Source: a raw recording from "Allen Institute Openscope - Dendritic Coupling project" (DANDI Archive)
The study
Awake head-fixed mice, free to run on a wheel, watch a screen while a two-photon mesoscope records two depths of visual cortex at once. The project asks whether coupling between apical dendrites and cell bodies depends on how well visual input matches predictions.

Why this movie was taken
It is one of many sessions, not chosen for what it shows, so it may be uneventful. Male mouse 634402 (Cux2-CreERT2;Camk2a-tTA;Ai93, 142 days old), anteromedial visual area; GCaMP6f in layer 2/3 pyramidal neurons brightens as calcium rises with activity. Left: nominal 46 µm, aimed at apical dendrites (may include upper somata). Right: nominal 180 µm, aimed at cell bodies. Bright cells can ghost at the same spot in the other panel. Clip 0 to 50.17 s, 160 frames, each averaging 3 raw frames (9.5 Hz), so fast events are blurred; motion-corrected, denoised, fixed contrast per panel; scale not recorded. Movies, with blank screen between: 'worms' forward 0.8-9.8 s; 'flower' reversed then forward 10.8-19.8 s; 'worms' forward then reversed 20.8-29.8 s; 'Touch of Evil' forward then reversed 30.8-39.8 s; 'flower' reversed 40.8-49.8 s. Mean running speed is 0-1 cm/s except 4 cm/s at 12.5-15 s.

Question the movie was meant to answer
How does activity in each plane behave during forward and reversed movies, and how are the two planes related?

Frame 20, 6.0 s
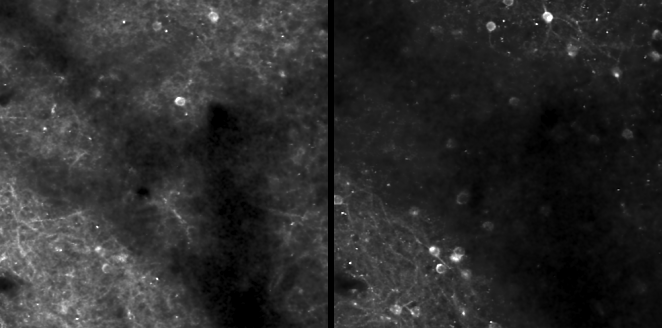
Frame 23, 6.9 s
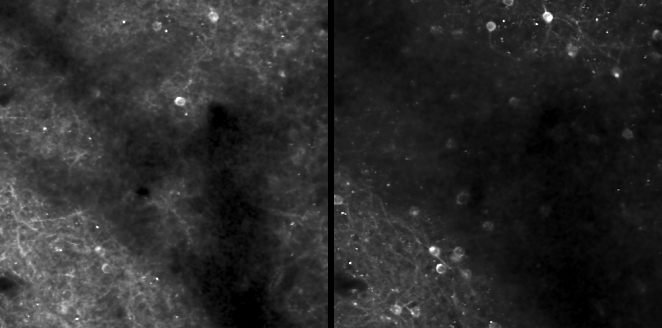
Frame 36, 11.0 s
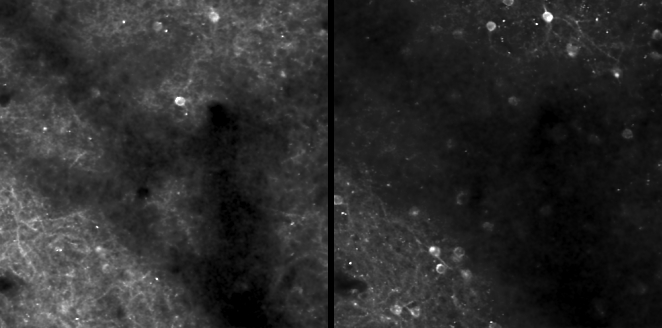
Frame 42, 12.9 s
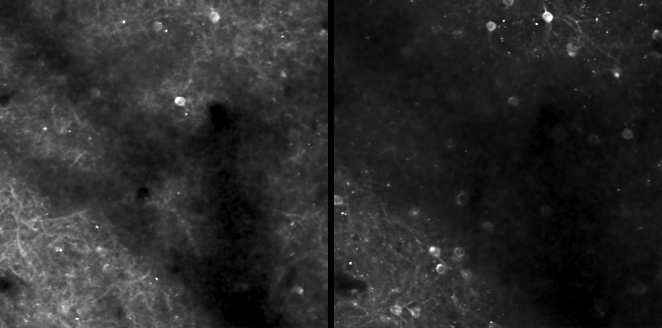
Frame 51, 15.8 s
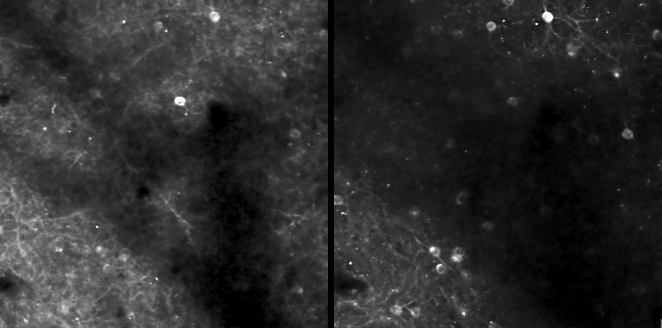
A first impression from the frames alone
Distant shallow neurites join the deep neuron on some events and fail on others. Seen: the shallow set brightens clearly with the deep neuron near 6.0, 15.8-16.1, 26.2 and 46.1 s. It is only a faint thread at 36.0 s, when the soma is as bright as in any earlier event, and barely stirs at 47.3 s, when the soma nearly repeats its 46.1 s flare. The curved segment remains visible as a thread after 46.1 s, so it had not left focus. Inference: if the neurites belong to this neuron, this is a conditional loss of apical coupling, which is what the project seeks. More simply, they belong to other cells that share a common drive. The large lateral distance favours the second reading. The 36.0 s failure falls in 'Touch of Evil', and the 47.3 s failure follows one second after a strong event.

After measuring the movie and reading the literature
Shallow processes sometimes miss a timed burst
Fine processes near the brain surface lit up strongly with one deeper nerve cell in four of its six bursts and only faintly in two; they more likely belong to other cells driven at the same moment of each film clip, but this movie cannot show whether they are connected.

The mismatch is real, but whether it is dendritic uncoupling cannot be told here. The deciding test, tracing the processes in a z-stack, could not be run.

The deep soma has six calcium events in 50 s. A curved shallow segment 165 px away brightens strongly in four. At 36.0 s the soma gains .47, second only to .51, while the segment gains .06 against .24-.39 in its strong events; the beaded process and a neighbouring spot stay silent. Shift, texture and the soma's ghost are normal then, and unsaturated pixels agree. At 47.3 s the case is weaker: the soma event and ghost are smaller, and the beaded process reaches about half its previous amplitude. The curved segment still shows a small peak in all six events, so 'fail' overstates it.

I favour separate cells with a shared drive, at about 70%. Two deep cells fire in five of five clips, and the curved segment strongly in four, all 4.8-5.1 s after clip onset, across three films and both directions (shuffle p=5e-5 for the soma). Such a trigger can synchronise unconnected cells. The segment follows a neighbouring shallow spot better than the soma (r=.93 against .68), even after removing the soma's signal (.91; .81 without the running-related 16 s event). No process is seen running from it to the soma. It peaks a frame late in two of four strong events, and the two deep cells also part company at 37.2 and 47.3 s.

Several results point the other way. No strong curved event occurs without the soma. A soma link survives removing the neighbouring spot (.57), and grows to r=.86 when odd periods are excluded, while the link between curved and beaded processes given the soma falls to .17. The lag is one frame of averaged data. A tuft weakly reached from its soma would look similar, so I keep variable coupling at about 20%. Its dependence on 'Touch of Evil' or on recent activity rests on one event each.

What triggers the ensemble is untested; a cut or switch near 4.5 s is a guess the record does not support or deny. Of three other natural-movie clips, one has convincing locking, at 2.8 s; two are weak; two Gabor clips show none.

Brief, precisely timed, gain-variable episodes during movies are known in V1 (PMC8397750). No paper from this dandiset was found. What is left as new is a similar clip time across films, in five trials of one animal, from 1.3% of the session.

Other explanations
(a) Variable or graded coupling of one neuron's tuft to soma A (or B): about 20%. For: strong events never without A, weak response in 6 of 6, normal ghost and focus at 36.0 s. Against: distance 165 px (scale unknown), no visible path to A, stronger link with p62, variable lag. 'Touch of Evil' as the condition is 1 event in 1 clip; 'recent event' is 1 event.
(b) Artefact as main cause: about 5%. Against at 36.0 s: shift, texture and ghost all normal. At 47.3 s the ghost is also low, so denoising or averaging may exaggerate that miss.
(c) Crosstalk or optical contamination: cannot explain the strong curved events, as no matching deep structure is seen; it might contribute to the small peaks, untested.
(d) Running/arousal: may explain the extra-large, prolonged 16 s event (4 cm/s at 12.5-15 s) but not the other three strong ones.
Remainder about 5%: other. Separately, whether the shallow neurites are one arbor or several is undecided.

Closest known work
Nearest opened: PMC8397750 (passages): V1 L2/3 cells fire sparse, precisely timed episodes of variable gain during a movie, overlapping between neurons. Same kind of event. Left as new here: AM, two planes, and a similar clip time across differing films and directions, in five clips of one animal, cause unknown.
PMC6974354 (passages): L5 V1; tuft branches of one neuron correlate at .92, branch-specific events <3%, and transient frequency declines from soma to tuft. The first favours separate cells here (r=.68 to A), the last is what rival (a) would predict; L5, not L2/3.
PMC10860604 (passages): context-dependent dendro-somatic coupling discussed; not the same neurons.
PMC10192216 (passages): dendritic segments often independently active; one plane.
PMC7018721 and PMC13496207: abstracts only, leads.

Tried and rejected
Focus and motion: no change at 36.0 s. Saturation: at most 17% of mask pixels in tabulated frames; unsaturated halo keeps the ordering. Shallow partner of A: besides the ghost only part of the curved segment passed a loose all-six threshold, which speaks for a link, not against. Whole-field step in every clip: not consistent (pair r .07, .21). Shared 5 s burst in other movies: not seen in pooled traces. Correlations with odd periods removed: weakened my case and lowered its probability.
Raw-data handling: measurements use averaged (3 raw frames), denoised, downscaled 8-bit frames; 480 of 37,414 raw frames. Averaging blurs timing, so a one-frame lag is not proof; denoising can change amplitudes of brief events; the clip's five trials could be unrepresentative. None of these readily produces the 36.0 s miss beside a normal ghost. The panels are single planes, so no depth projection is involved.

